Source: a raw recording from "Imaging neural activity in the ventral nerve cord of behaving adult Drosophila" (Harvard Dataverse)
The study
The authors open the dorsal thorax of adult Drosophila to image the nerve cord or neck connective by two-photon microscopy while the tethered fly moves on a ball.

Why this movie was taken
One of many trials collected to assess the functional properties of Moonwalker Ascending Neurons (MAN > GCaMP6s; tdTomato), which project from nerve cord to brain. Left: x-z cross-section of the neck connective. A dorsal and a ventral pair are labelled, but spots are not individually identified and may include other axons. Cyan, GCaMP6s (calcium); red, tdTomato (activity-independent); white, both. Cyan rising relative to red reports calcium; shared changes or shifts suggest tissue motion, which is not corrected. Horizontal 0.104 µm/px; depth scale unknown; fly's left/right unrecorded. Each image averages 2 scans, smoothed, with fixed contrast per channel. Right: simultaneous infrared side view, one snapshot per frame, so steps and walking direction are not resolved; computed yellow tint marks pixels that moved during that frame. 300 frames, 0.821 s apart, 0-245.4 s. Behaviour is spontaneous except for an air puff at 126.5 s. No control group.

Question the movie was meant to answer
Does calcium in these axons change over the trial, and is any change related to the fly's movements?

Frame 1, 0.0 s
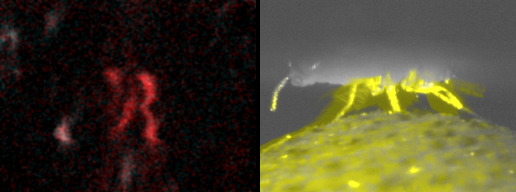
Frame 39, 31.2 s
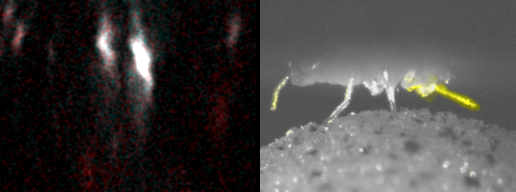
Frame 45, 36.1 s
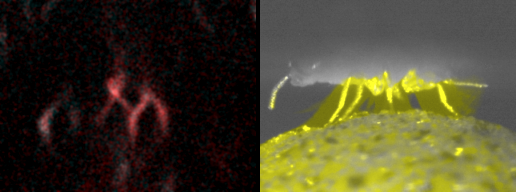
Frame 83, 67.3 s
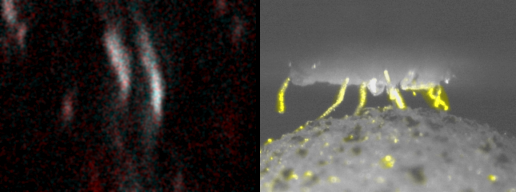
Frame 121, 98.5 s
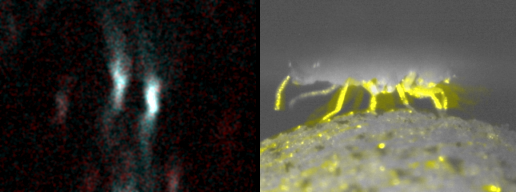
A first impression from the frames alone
The neighbouring profile may change in antiphase with the central axons. Frames: the notes treat this profile as a steady tdTomato-rich reference, but across the sheets it looks paler, with more GCaMP, when the central axons are low (0.0, 34.5, 36.1, 41.9, 105.1, 146.9, 160.9, 224.1 s). It looks redder when they are high (20.5, 48.4, 55.8, 97.7, 129.7, 180.6, 210.1 s). At 232.3 s the notes record a peripheral profile richer in GCaMP than the central axons. Inference: it may be a different ascending axon, active or disinhibited when the central pair is silent. Alternatives are a focus change between overlapping structures, or uneven background. If real, it is not a neutral control for motion.

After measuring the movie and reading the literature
Side spot shows no clear opposite-phase change
In the 196 of 300 frames where it could be measured, the small labelled spot beside the main nerve fibres kept nearly the same green-to-red ratio while the main fibres' calcium signal rose and fell about ninefold, so the suspected opposite-phase change is not there at a size the eye could see.

What could not be tested comes first. The lateral spot is measurable in 196 of 300 frames of one trial from one fly, and in only 33 of 86 standing frames, because its signal is dimmer when the fly stands. The same spot cannot be identified in the three other flies. Its identity is unknown.

The question is whether this spot carries calcium signals opposite to the central axons, as a rest-active ascending axon might. The central green-to-red ratio swings from 0.16 to 1.38. By eye the lateral spot seems paler when the centre is red; cropped away from the centre, it looks much the same in both states.

Measured with masks drawn on red alone, the ratio is 0.515 when the centre is low (55 frames) and 0.506 when it is high (86 frames); rho -0.12, circular-shift p 0.16. The difference is +1.7% of the mean, with a confidence interval of -2.5 to +5.2%. In the frames the first reader listed it is 0.555 (8 of 8) and 0.558 (6 of 7). At 232.3 s the spot is at 0.55 and the centre has fallen to 0.37, so it looks greener without changing.

The method can see an effect: an added ±2% antiphase change is detected over all frames, though standing frames alone need ±5%. Left and right central axons correlate at 0.98.

Some results lean the other way. The correlation is negative at every lag tested, to -0.21, and a mask drawn on green gives rho -0.22, p 0.022, though that mask is selected by the signal under test. Pooled ratios differ by about 3%. A top-left spot leans the same way, and this persists at about 4% when it is inside the field, with an interval including zero. A small common artefact, or a small real effect, remains possible.

Could processing produce the impression? Yes. Fixed per-channel contrast and the overlay make a constant ratio look different beside a changing neighbour. Averaging two scans and 0.82 s sampling hide faster changes, motion within a frame distorts the spot, and smoothing mixes neighbouring pixels. Visual contrast is my inference, not tested.

In the three other movies, none of 15 pairs of profiles is significantly opposed. The source paper analyses only the dorsal pair. Later work found rest-encoding ascending neurons in other lines, so the idea was reasonable.

Conclusion: a visible antiphase change is not there. For this comparison the spot is steady to within about 5% in measured frames, less certain when standing. Low score.

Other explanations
1. Weak real antiphase, up to about 5% (about 10%, overlapping none of the above): for it, negative rho at all lags, green-mask rho -0.22 p 0.022, pooled 3% difference. Against it, red-mask shift p 0.16, CI includes zero, standing 0.524 vs 0.524, named frames equal, and the sign of the mean difference turns without background subtraction though rho stays at -0.10.
2. Shared small artefact, such as green haze or background handling (can itself produce rival 1's lean): the top-left spot shows a similar lean, 0.661 vs 0.636, rho -0.18, shift p 0.01, bootstrap +3.8%, CI -0.8 to +8.4%. I first called this an image-edge effect; that is not supported, since in-frame it is still +4.4% (CI -1.7 to +9.8%; 18 low and 8 high frames). Its cause is open.
3. Focus or motion changing the ratio: the profile's red signal is dimmer when standing (box 0.011 vs 0.024, rho with movement 0.49), but the ratio only weakly follows brightness (rho 0.15) and position-matched frames show no clear change.
4. A large change hidden in unmeasured frames (about 2%): 104 frames, no green-defined profile among them above threshold.

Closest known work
PMC6197219 (opened): nearest, same data; analyses the dorsal pair because it changes; reports neither this profile nor antiphase. PMC10076225 (opened, selected passages): survey of ascending neurons in the same kind of neck cross-section; one line (SS27485) encodes resting, others walking; MANs encode pushing and backward walking. Same: ascending axons with different state tuning are known. Differs: other lines, and not this profile. PMC12222017 (title and opening only): connectome, no activity. Nothing new is left, as no effect was shown.

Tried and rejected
First tracking: loose mask, noise passed as profile, ratios near zero; rho +0.10. Second pass: some masks gave false ratios of 0.1-0.2 and up to 1.2; its low/high means run the other way (0.488 vs 0.524), and a position-matched subset gave 0.533 vs 0.512 (MWU p 0.029, shift p 0.09), which became 0.518 vs 0.509 after edge exclusion. Claim withdrawn after re-check: that the top-left effect is an image-edge effect. Claim corrected: removing background subtraction flips the means but rho stays -0.10. Detector undershoot: blank left background vs central green rho -0.06. Clipped pixels about 0.03%, no duplicate frames.

